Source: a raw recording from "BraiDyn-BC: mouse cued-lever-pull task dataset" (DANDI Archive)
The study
Water-restricted, head-fixed mice learn over 15 sessions to pull a lever with the right forelimb within 1 s of a tone and hold it for a water drop, while the whole dorsal cortex is imaged. Mice are also imaged at rest and, after training, under anaesthesia with sensory stimuli.

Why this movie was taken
It is one recording of many, collected to relate cortex-wide activity to movement and learning; nobody chose this clip for what it shows. Awake female VG1-GC#73 (VGluT1-Cre::Ai162, 129 days old), training day 11. GCaMP6s in excitatory neurons reports population calcium, not single cells, through intact skull. Olfactory bulbs top, visual cortex bottom, left hemisphere left. Left panel: blue-excited fluorescence, fixed contrast. Right panel: blue minus violet dF/F against each pixel's 25th percentile in the clip, -6.2% (black) to +35.6% (white); some blood-flow signal remains on vessels. 0 to 59.4 s, 199 frames, 9 raw frames averaged into each (about 0.3 s), so faster events blur. No spatial scale. Tones (0.2 s), all without a pull or water: 3.9, 8.9, 13.7, 18.0, 22.3, 26.7, 31.2, 35.7, 40.3, 44.5, 49.4, 53.6, 58.5 s. Lick contacts: 31.6, 56.4-56.6 s. Load-sensor movement: 0.1-0.6 of session average per 2 s, except 1.0 at 56-58 s.

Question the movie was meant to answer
How does activity across dorsal cortex vary over time, and does it relate to tones, licks or body movement?

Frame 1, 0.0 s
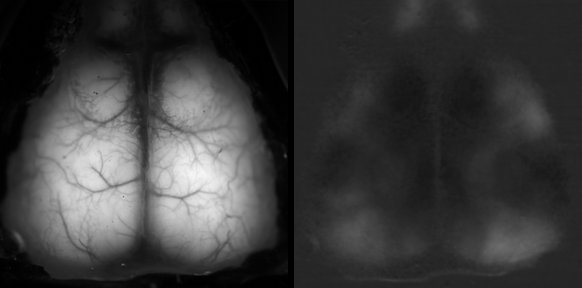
The excitatory neurons of the dorsal cortex carry GCaMP6s, which brightens as calcium enters active cells and their processes, so each patch reports the summed activity of many neurons, mostly in upper layers and their neuropil. Both hemispheres are in view, from the olfactory bulbs through frontal motor and somatosensory areas to retrosplenial and visual cortex. These areas are linked by thalamic input, long-range corticocortical axons and the callosum, so activity commonly appears as mirrored, area-shaped patterns that also follow arousal and movement. This thirsty, trained mouse will hear tones that once prompted a lever pull but will not pull here, which lets sensory, spontaneous and movement-related activity be compared.

Before any tone, the cortex is in a quiet but uneven state. Visual cortex is moderately active on both sides, more on the right, and a lateral frontal patch on the right, probably orofacial sensorimotor cortex, is raised with only a faint left counterpart. The olfactory bulbs are also slightly up, perhaps with sniffing. Medial frontal cortex and the lateral somatosensory fields, probably including barrel cortex, sit near or just below their own low baseline. With no tone or lick yet, this pattern is ongoing activity; one frame cannot show whether it is rising or decaying.

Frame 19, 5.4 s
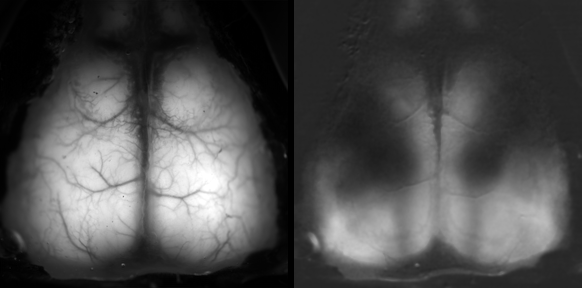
The dorsal cortex moves from quiet, shifting local activity into a large, bilateral medial and posterior state. The opening visual activity falls unevenly, returning as two small paired patches at 1.2 s before visual and central cortex sink below baseline at 2.1-2.4 s. Before the tone, retrosplenial cortex rises on both sides and peaks near 2.7 s, joined by paired lateral patches, probably barrel cortex, then fades by 3.6 s, so symmetric networks also engage spontaneously.

At 4.2 s, about 0.3 s after the tone, nearly the whole cortex rises modestly, most in right visual cortex (about 9%). This could be a brief tone response, but it has faded by 5.1 s. Visual, retrosplenial and medial frontal cortex then jump to strong activity within one 0.3 s step at 5.4 s, while central somatosensory fields, probably limb and trunk, stay low. Direct auditory responses usually begin within tens of milliseconds, so this later state is probably arousal, expectation or internally generated; one tone cannot exclude coincidence. No licking and little load-sensor movement argue against a large body movement, though whisker or face movements were not measured. Vessel outlines show that blood flow or slight brain shift contributes, but cannot easily explain these area-shaped changes.

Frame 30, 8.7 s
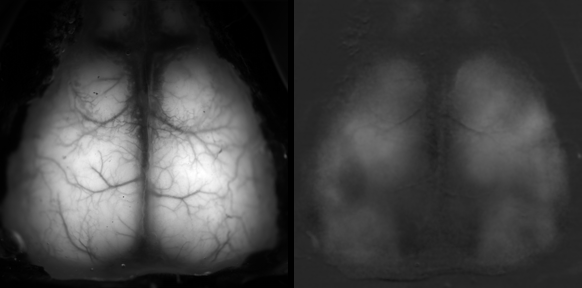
The excitatory network does not hold the 5.4 s state but repeats it. Visual, retrosplenial and medial frontal activity collapses on both sides by 6.0 s, then returns in three further surges at 6.3, 7.2 and 7.8 s, each taking right visual cortex above 30%. Anterolateral frontal cortex joins only from 7.2 s. These surges, 0.6-0.9 s apart, continue to almost 4 s after the tone, without licking or much load-sensor movement. That weakens the case that the first was a tone response and favours recurring spontaneous activity, probably coordinated by callosal, thalamocortical and neuromodulatory inputs. Swings within 0.3 s are also faster than blood flow usually changes.

Central somatosensory fields stay low through the 7.2 s peak, then partly fill in from 7.5 s, while posterior activity peaks once more at 7.8 s and fades from 8.1 s. By 8.7 s the balance has reversed: retrosplenial cortex is low, while central and lateral sensorimotor fields are modestly raised, more extensively on the right. This shift precedes the 8.9 s tone, so that tone will meet a different cortical state; an unmeasured whisker, face or posture change could have contributed.

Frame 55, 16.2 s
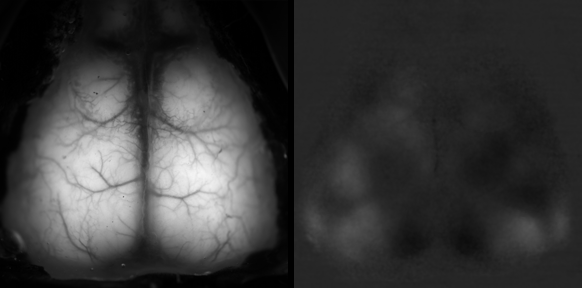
The excitatory network drops into a deep trough, re-engages almost the whole dorsal cortex in steps, passes to visual cortex, then narrows to local activity. Right-dominant frontal and lateral activity outlasts the 8.9 s tone, but by 9.9-10.2 s both hemispheres are low and visual cortex falls furthest below baseline. This could be reduced spiking after the earlier surges or imperfectly corrected blood-flow absorption; tone-evoked suppression is possible but unproven.

Medial frontal and retrosplenial cortex lead a first recovery at 10.5-10.8 s, which fails by 11.4 s. Frontal and right barrel-like cortex rise at 12.0 s with visual cortex still at its floor, and activity is widespread by 12.6 s. Central somatosensory fields now join too, though less strongly, so they are not always excluded from these surges. This state precedes the 13.7 s tone; spontaneous arousal or expectation could have caused it.

At 13.8 s the lateral frontal areas have already disengaged while the medial frontal and retrosplenial areas stay active. Visual cortex climbs on both sides to a peak at 14.1 s, 0.4 s after the tone, which could reflect tone-linked arousal, but it fell after the 8.9 s tone. By 15.0 s mainly paired visual and lateral, probably whisker-related, somatosensory patches persist. They weaken by 16.2 s as medial posterior cortex dips on both sides. The three tones so far share no consistent response, although brief auditory signals could be missed.

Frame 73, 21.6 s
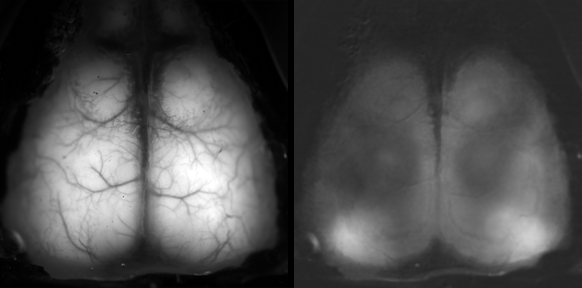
The excitatory network shows that visual cortex can be recruited separately from the midline and frontal network. Around the 18.0 s tone, activity is modest in medial frontal cortex and stronger in right than left lateral somatosensory cortex. By 18.9 s both visual areas are strongly active, with a slight rise in the olfactory bulbs, while retrosplenial cortex stays near baseline. A tone-linked arousal or eye-movement effect is possible, since visual cortex also rose after the 13.7 s tone, but it fell after the 8.9 s tone, so spontaneous activity fits as well.

By 19.8 s the visual activity is gone and the somatosensory fields are low. Frontal and lateral somatosensory areas rise from 20.1 s while visual cortex dips, and at 20.7 s retrosplenial cortex joins them on both sides, partly resembling the pre-tone pattern at 2.7 s and so favouring a recurring internal motif. At 21.6 s retrosplenial activity holds at about 12% as visual cortex becomes dominant over a broad elevation, with central somatosensory cortex relatively spared. Visible vessel edges suggest that blood flow or brain shift adds to this elevation. No licking accompanies the sequence, and the 22.3 s tone has yet to sound.

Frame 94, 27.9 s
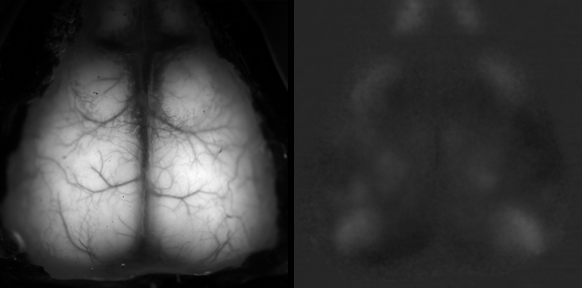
The excitatory network shifts from a visual to a frontal and somatosensory state across the 22.3 s tone, then disengages slowly. Visual cortex peaks at 21.9 s together with right lateral, probably whisker-related, somatosensory cortex, and as it falls the frontal motor and lateral somatosensory areas of both sides climb, to be strongly active at 22.8 s with visual cortex low. Whisker sensory and motor cortices are reciprocally connected, so whisking or arousal could recruit them together. Most of the rise was already under way by 21.9-22.2 s, so the tone can at most have prolonged it; whiskers were not measured.

Frontal areas fall to about half by 23.7 s, partly at the pace of GCaMP6s decay, while left barrel-like cortex holds longest, and medial posterior cortex dips at 24.6 s. By 25.8 s the left somatosensory areas exceed the right, so the hemispheres are not strictly locked. Midline, lateral and visual areas rise again from 26.4 s, crest around the 26.7 s tone and are already easing at 27.0 s, with central somatosensory cortex spared, arguing against a fixed tone response.

By 27.9 s most of cortex is quiet, leaving visual and lateral frontal patches and raised olfactory bulbs. This resembles the opening state and may accompany sniffing or facial movement; no lick is recorded.

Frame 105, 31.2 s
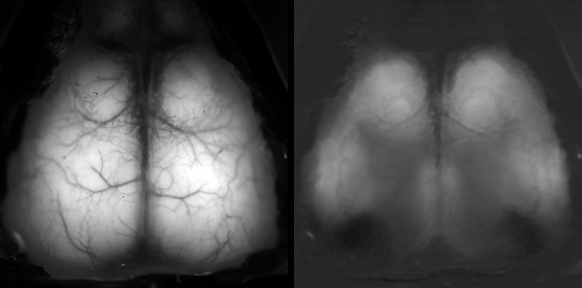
The excitatory network swings from a frontal and barrel-like state through visual cortex and back, the return coming just before a lick. At 28.5 s a right lateral somatosensory patch, probably whisker or face cortex, is active while neighbouring cortex is low, so this hemisphere can engage locally. By 28.8 s it has a mirrored partner, with paired medial frontal patches, while visual cortex is below baseline. Retrosplenial cortex crests at 29.1 s. Visual cortex then becomes active, first slightly more on the right, and peaks on both sides at 29.7 s as frontal and lateral areas dip.

Frontal and lateral somatosensory areas make a small step up at 30.6 s and sag at 30.9 s. At 31.2 s they jump from about 4% to 17-20%, with retrosplenial cortex, while lateral visual cortex stays just below baseline. Only the small first step leads the 31.6 s lick contact by about 1 s. Most of the rise comes about 0.4 s before the lick and coincides with the 31.2 s tone, so tone-prompted arousal, licking preparation, unmeasured face movement and expectation all fit. The lick-free surge at 22.8 s shows that this pattern does not require licking. Visible vessel edges suggest that slight brain shift or blood flow adds some signal.

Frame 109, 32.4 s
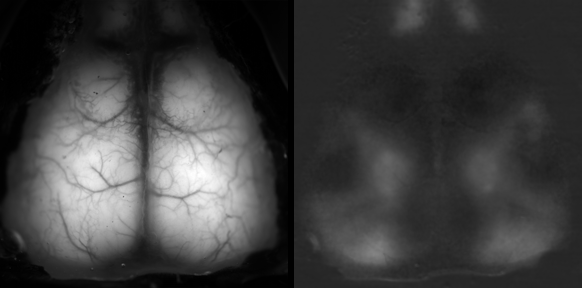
The excitatory network passes from frontal and lateral sensorimotor cortex to central somatosensory and visual cortex around the single 31.6 s lick. Frontal activity is already falling at 31.5 s, as central somatosensory fields, probably limb and trunk, join a broad elevation. These fields stand out on both sides by 31.8 s, more compactly on the left, and remain active at 32.1 s while frontal and retrosplenial areas drop out. They were relatively spared in most earlier surges, so this sequence is not just a repeat of 22.8 s.

A small limb or postural adjustment could produce such feedback: load-sensor movement is only 0.4-0.5 of the session average from 30 to 34 s, but that is up from mostly 0.1-0.3 since 6 s. Tone-linked arousal or spontaneous propagation also fits. Visual cortex recovers from its dip, and the olfactory bulbs rise progressively from 31.5 s, perhaps with sniffing around the lick. By 32.4 s the central patches are fading and frontal cortex is below baseline, through calcium decay and probably reduced firing, with imperfect blood-flow correction possible. One lick cannot establish cause.

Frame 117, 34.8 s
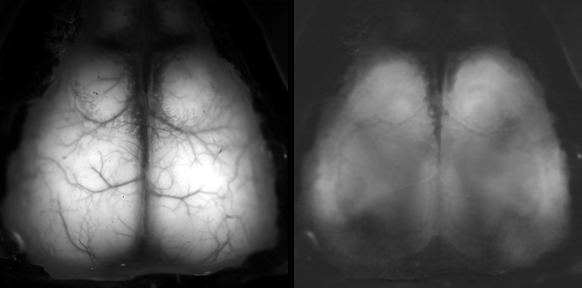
The excitatory network falls into its deepest trough so far, then re-engages almost the whole dorsal cortex within about 1 s. The central somatosensory patches linger at about 8% through 32.7 s with visual cortex. They then decay, and by 33.9 s frontal and especially lateral somatosensory areas lie well below baseline on both sides. Reduced firing and calcium clearance probably dominate, although delayed blood-flow absorption after the earlier surge could deepen the trough. The olfactory bulbs stay raised meanwhile, so this is not a uniform loss of light.

Anterolateral frontal cortex, probably including orofacial motor areas, recovers first on both sides at 34.2 s while visual cortex is still at its floor. At 34.5 s the left frontal and central areas recover broadly, while right lateral somatosensory cortex is still low and a right posterior visual patch is active. By 34.8 s frontal, lateral somatosensory and retrosplenial areas are strongly active on both sides, and the bulbs have dimmed. This state resembles 31.2 s, yet precedes the 35.7 s tone and has no lick, favouring a recurring internal or arousal-linked state. Visible vessel edges suggest some brain shift or blood-flow contribution.

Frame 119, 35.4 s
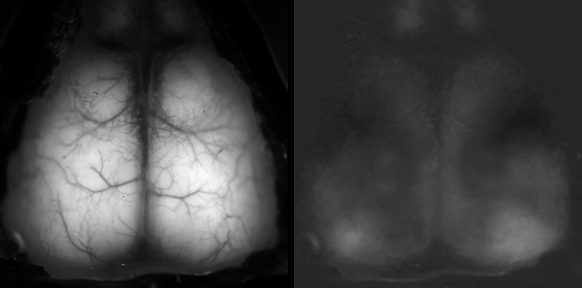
The excitatory network swings from the frontal and lateral somatosensory state back to visual cortex within 0.6 s, before the 35.7 s tone. Frontal activity falls first: by 35.1 s it has sunk into an even elevation, while retrosplenial cortex holds and visual cortex has begun to rise. By 35.4 s most of the cortex is near baseline. Visual patches stand out on both sides, more extensively on the right, while right lateral frontal cortex dips below baseline.

The blue-excited fluorescence dims too, so the fall is not created by the correction. It is fast for GCaMP6s decay, so firing has probably dropped sharply, and fading brain shift or blood-flow signal may add to it.

The olfactory bulbs rise again as frontal cortex disengages, as after 31.2 s but now without a lick, so that coupling does not require licking and may reflect sniffing rhythm. Central somatosensory cortex stays low this time, which fits, but does not prove, a lick- or posture-related origin for its earlier activity.

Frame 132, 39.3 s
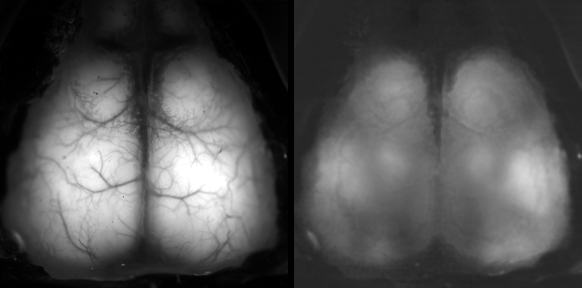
The excitatory network goes from a brief frontal activation into another deep trough, then rebuilds from the midline outward. Anterolateral frontal cortex begins to rise around the 35.7 s tone, and at 36.0 s it is strongly active on both sides over a broad elevation. This region probably includes orofacial motor areas, so a tone-prompted but unexpressed lick plan is possible, though earlier tones lacked this pattern and the same region rose at 34.2 s without a tone.

By 36.6 s only weak right lateral frontal and paired central patches remain, while the olfactory bulbs stay raised. At 37.2 s nearly all cortex is far below baseline except retrosplenial cortex, so midline circuits are not silenced with the rest; delayed blood-flow absorption may deepen the trough.

Retrosplenial and medial frontal areas lead recovery at 38.1 s. Visual cortex, stronger on the right, follows, then lateral, probably whisker-related, somatosensory cortex by 39.3 s, also right-dominant, with paired central patches. These patches now appear without a lick or large load-sensor movement, weakening my link to the 31.6 s lick; small limb or whisker movements remain possible. The surge precedes the 40.3 s tone.

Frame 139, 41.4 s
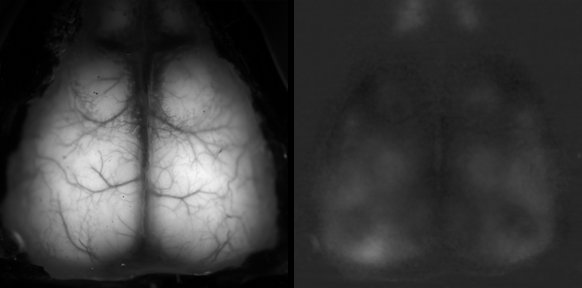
The excitatory network holds a whisker-like sensorimotor state for about 1 s, crowns it with one of the clip's largest visual surges just after the tone, then lets it go across both hemispheres. By 39.6 s left lateral somatosensory cortex, probably barrel field, matches the right at about 28%, and medial frontal motor cortex strengthens with them. Reciprocal motor-barrel connections and whisking feedback could sustain this pairing, but whiskers were not measured. By 40.2 s the left barrel region has weakened more than the right, so each side probably also has its own input.

This state precedes the 40.3 s tone. At 40.5 s, within about 0.2-0.5 s of it, visual and retrosplenial cortex jump on both sides, right visual cortex from about 11% to 34%, and blue-excited fluorescence rises too, so the correction did not create it. Tone-linked arousal could have triggered or enlarged this surge, but equally large ones at 6.3-7.8 s came later after a tone.

The surge is falling by 40.8 s and mostly gone by 41.1 s. By 41.4 s most of cortex is near or below baseline, leaving faint somatosensory patches and a focal left visual patch, the reverse of the usual right bias. The olfactory bulbs rise again as frontal cortex disengages, without a lick, perhaps reflecting sniffing or brain state.

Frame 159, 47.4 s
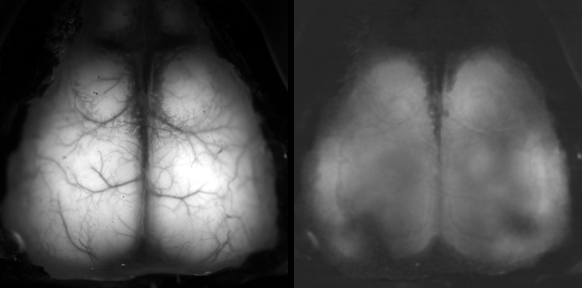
The excitatory network passes through two troughs, each left first by frontal cortex, and then re-engages almost the whole dorsal cortex. At 42.0 s nearly all cortex except the midline is below baseline. At 42.3 s lateral somatosensory and visual cortex remain far below it, while anterolateral frontal cortex has begun to recover on both sides and a small paired midline patch is slightly raised. Paired bands, probably limb sensorimotor cortex, rise by 42.9 s, and visual patches follow, strengthening by 44.4 s, around the 44.5 s tone.

By 45.3 s, 0.8 s after that tone, nearly all cortex is below baseline with only the olfactory bulbs raised. Tone-linked suppression is possible, as after 8.9 s, but the 42.0 s trough did not closely follow a tone.

Anterolateral frontal cortex again recovers first, at 45.6-46.2 s, with a brief barrel-like rise at 45.9 s, while visual cortex stays at its floor until midline areas join at 46.5 s. By 47.4 s the lateral, probably whisker-related, fields dominate a widespread surge that spares posterior-lateral visual patches and dims the bulbs. Without licking or much load-sensor movement, this probably reflects arousal or unmeasured whisking; visible vessel edges suggest blood flow or brain shift contributes.

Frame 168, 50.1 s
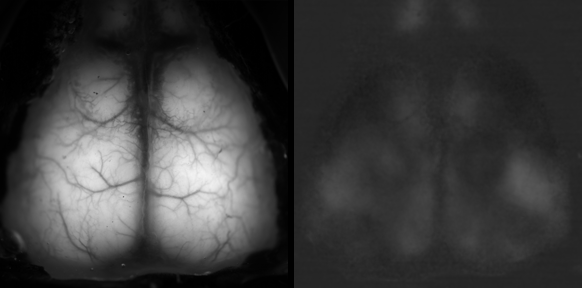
The excitatory network carries the surge from barrel-like cortex into visual cortex, then sheds it area by area. By 47.7-48.0 s the right lateral, probably barrel, field strengthens to about 28% with paired medial frontal patches, while its left counterpart stays at about 18%. By 48.3 s the previously spared visual cortex is strongly active on both sides, more on the right, where signal reaches the top of the clip's range. Corticocortical spread is possible, but whisking, eye movement or arousal could drive both areas in turn. Visible vessel edges suggest some brain shift or blood-flow signal.

Visual activity largely collapses by 49.2 s, whereas both barrel-like fields and frontal cortex persist, fitting continued whisker-related input or reciprocal motor-sensory activity. This all precedes the 49.4 s tone. Retrosplenial cortex rises briefly on both sides at 49.5-49.8 s, perhaps prompted by the tone, though similar rises occurred without one. By 50.1 s mainly a fading right barrel-like patch remains, and the olfactory bulbs rise again as frontal cortex disengages, without a lick.

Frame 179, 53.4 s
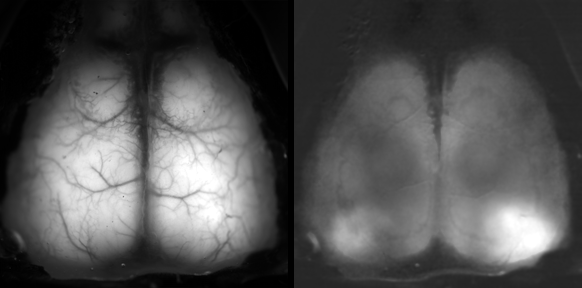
The excitatory network falls into another deep trough, then rebuilds into a very strong, right-dominant visual surge. As the barrel-like patches fade, paired frontal motor patches rise modestly at 50.7 s, and by 51.3 s most of cortex, frontal areas included, is below baseline. At 51.6 s visual and somatosensory cortex sink further while anterolateral frontal cortex is active again on both sides, so frontal circuits leave the shutdown first. The olfactory bulbs, though falling, are still slightly raised then, as they were during the 36.0 s frontal activation, so their rises do not simply require frontal disengagement, as I had suggested.

Medial frontal and retrosplenial areas follow at 52.2 s. Small visual patches appear at 52.8 s, and at 53.4 s activity covers a much larger visual area, the right jumping from about 8% to 35%, the top of the clip's range. The blue-excited fluorescence brightens there too, so the correction did not create the surge. Local recurrent excitation may amplify it, with eye movement or arousal as a trigger, but the jump is too fast to show how it spreads here. It precedes the 53.6 s tone and any lick, though visible vessel edges suggest added brain shift or blood-flow signal.

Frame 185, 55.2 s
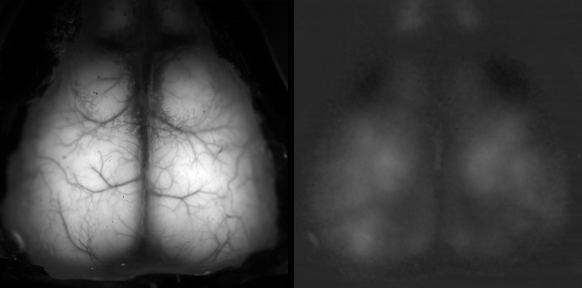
The excitatory network hands activity from visual cortex to central somatosensory cortex, probably limb and trunk, around the 53.6 s tone. The right visual surge is already falling at 53.7 s and merges into a broad elevation by 54.0 s, implying a sharp drop in firing, while frontal and lateral fields stay raised. Central fields, spared during the surge, emerge at 54.3 s and stand out on both sides at 54.6 s, 1 s after the tone.

This resembles the sequence after 31.2 s, when central patches also followed a tone, but the next lick is still over 1 s away. Tone-prompted limb or postural adjustment is possible, yet load-sensor movement is low and similar patches at 39.3 s preceded a tone, so a recurring internal sequence fits too.

By 55.2 s the central patches are fading alongside a left visual patch. Anterolateral frontal cortex is below baseline as the olfactory bulbs rise, perhaps through sniffing; delayed blood-flow absorption may deepen the frontal dip.

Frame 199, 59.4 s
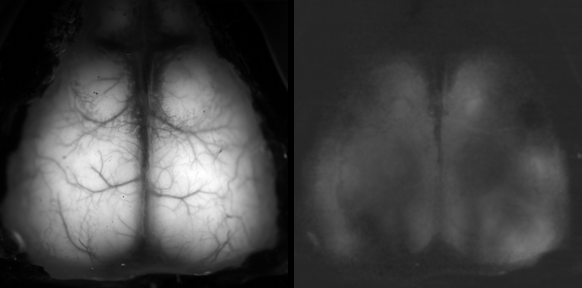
The excitatory network engages limb-like somatosensory cortex during the clip's largest recorded body movement, then shuts down and rebuilds. Central fields persist weakly at 55.8 s while frontal and lateral areas fall below baseline. They rise again at 56.4 s, with the licks, and by 56.7 s, within the load-sensor rise, are strongly active on both sides, probably from limb and trunk feedback. The intense midline signal follows the venous sinus and flashes for one 0.3 s step (9, 32, then 6%), so it is mostly vessel movement or displaced blood.

At 57.3 s central activity is stronger on the left and extends around a low, probably barrel, core, while medial frontal patches are also low. Whisker and frontal circuits may be suppressed as body areas engage. The olfactory bulbs reach their highest level of the clip at 57.6 s (about 10%), fitting sniffing during the movement.

Activity is already collapsing at 57.9 s, so the 58.5 s tone did not start the deep trough of 58.2-58.8 s. Medial frontal cortex is down with the rest at 58.5 s and is the first to recover, at 58.8 s. By 59.4 s medial frontal, retrosplenial, and right-dominant lateral and visual areas recover. The tone could contribute, but similar recoveries preceded tones, so movement links look stronger here than tone links.

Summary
Excitatory neurons of the dorsal cortex work as linked areas, coordinated by thalamic, corticocortical and callosal connections and by arousal. GCaMP6s shows their summed calcium, which here never settled but kept surging, handing over between areas and collapsing, often within a second. Local visual and right lateral frontal activity (0.0 s) gave way to a retrosplenial rise (2.7 s) and a train of visual, retrosplenial and medial frontal surges (5.4, 6.3, 7.2, 7.8 s). Visual-dominant states (14.1, 18.9, 21.6, 29.7, 35.4, 53.4 s) alternated with frontal and lateral, probably barrel, states (22.8, 28.8, 31.2, 34.8, 39.6, 47.4 s); at 40.5 and 48.3 s visual cortex surged on top of the barrel state. Central, probably limb and trunk, cortex engaged around the first lick (31.8 s), after a tone (54.6 s) and during the largest recorded movement (56.7 s). Troughs (10.2, 33.9, 37.2, 42.0, 45.3, 51.6, 58.5 s) were left first by frontal or midline cortex.

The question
The movie answers this partly. Activity varies greatly, mostly in mirrored area patterns with some one-sided events (12.0, 34.5, 47.7, 53.4 s). The thirteen tones had no consistent response: activity rose (31.2, 36.0, 40.5 s), fell (9.9 s) or barely changed, and surges also preceded tones (2.7, 12.6, 34.8 s). On average central cortex rose about 3% within 0.6 s, no more than expected at random times. The same measure found central and orofacial rises after tones in this mouse's previous session, so weak responses may be hidden by spontaneous surges. Frontal activity jumped 0.4 s before the 31.6 s lick, but with a tone, and matched lick-free surges. For body movement, the olfactory bulbs followed the load sensor best (rank correlation about 0.8 over 2 s bins); medial frontal and barrel-like cortex went the other way (about -0.5). Central cortex did not follow it overall and appeared without it (39.3 s), although it was strong at 56.7-57.3 s. Whisker, face and eye movements were not measured here.

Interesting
1. Frontal cortex was first or joint first out of seven troughs, anterolaterally at 34.2, 42.3, 45.6 and 51.6 s, and medially at 10.5, 37.5 and 58.8 s, sometimes with retrosplenial cortex; lateral visual cortex usually lagged. Frontal and midline networks might restart the cortex. Moderate confidence in the pattern, low in the cause, because delayed blood-flow absorption could deepen posterior troughs. Measure onset lags at full frame rate, then silence frontal or retrosplenial cortex.

2. The olfactory bulbs track body movement, highest at 57.6 s, and did so in three other awake recordings (0.5-0.8). Sniffing probably links them, as sniff timing predicts bulb output in awake mice (PMC3610170). They opposed medial frontal cortex here (-0.7), but not in this mouse's previous session. High confidence in the movement link, low in the frontal one. Record respiration and bulb electrical activity.

3. Visual and lateral somatosensory cortex often exchange dominance within about 1 s (21.6-22.8, 28.8-29.7-31.2, 34.8-35.4, 47.4-48.3 s), though they share the global swings. With the global signal removed they are opposed here (-0.6) and in three other recordings (-0.3 to -0.7), partly a consequence of that removal. This could reflect competition or alternating eye and whisker movements. Moderate confidence in the pattern, low in the mechanism. Film face and pupil, test in darkness, and perturb one area.

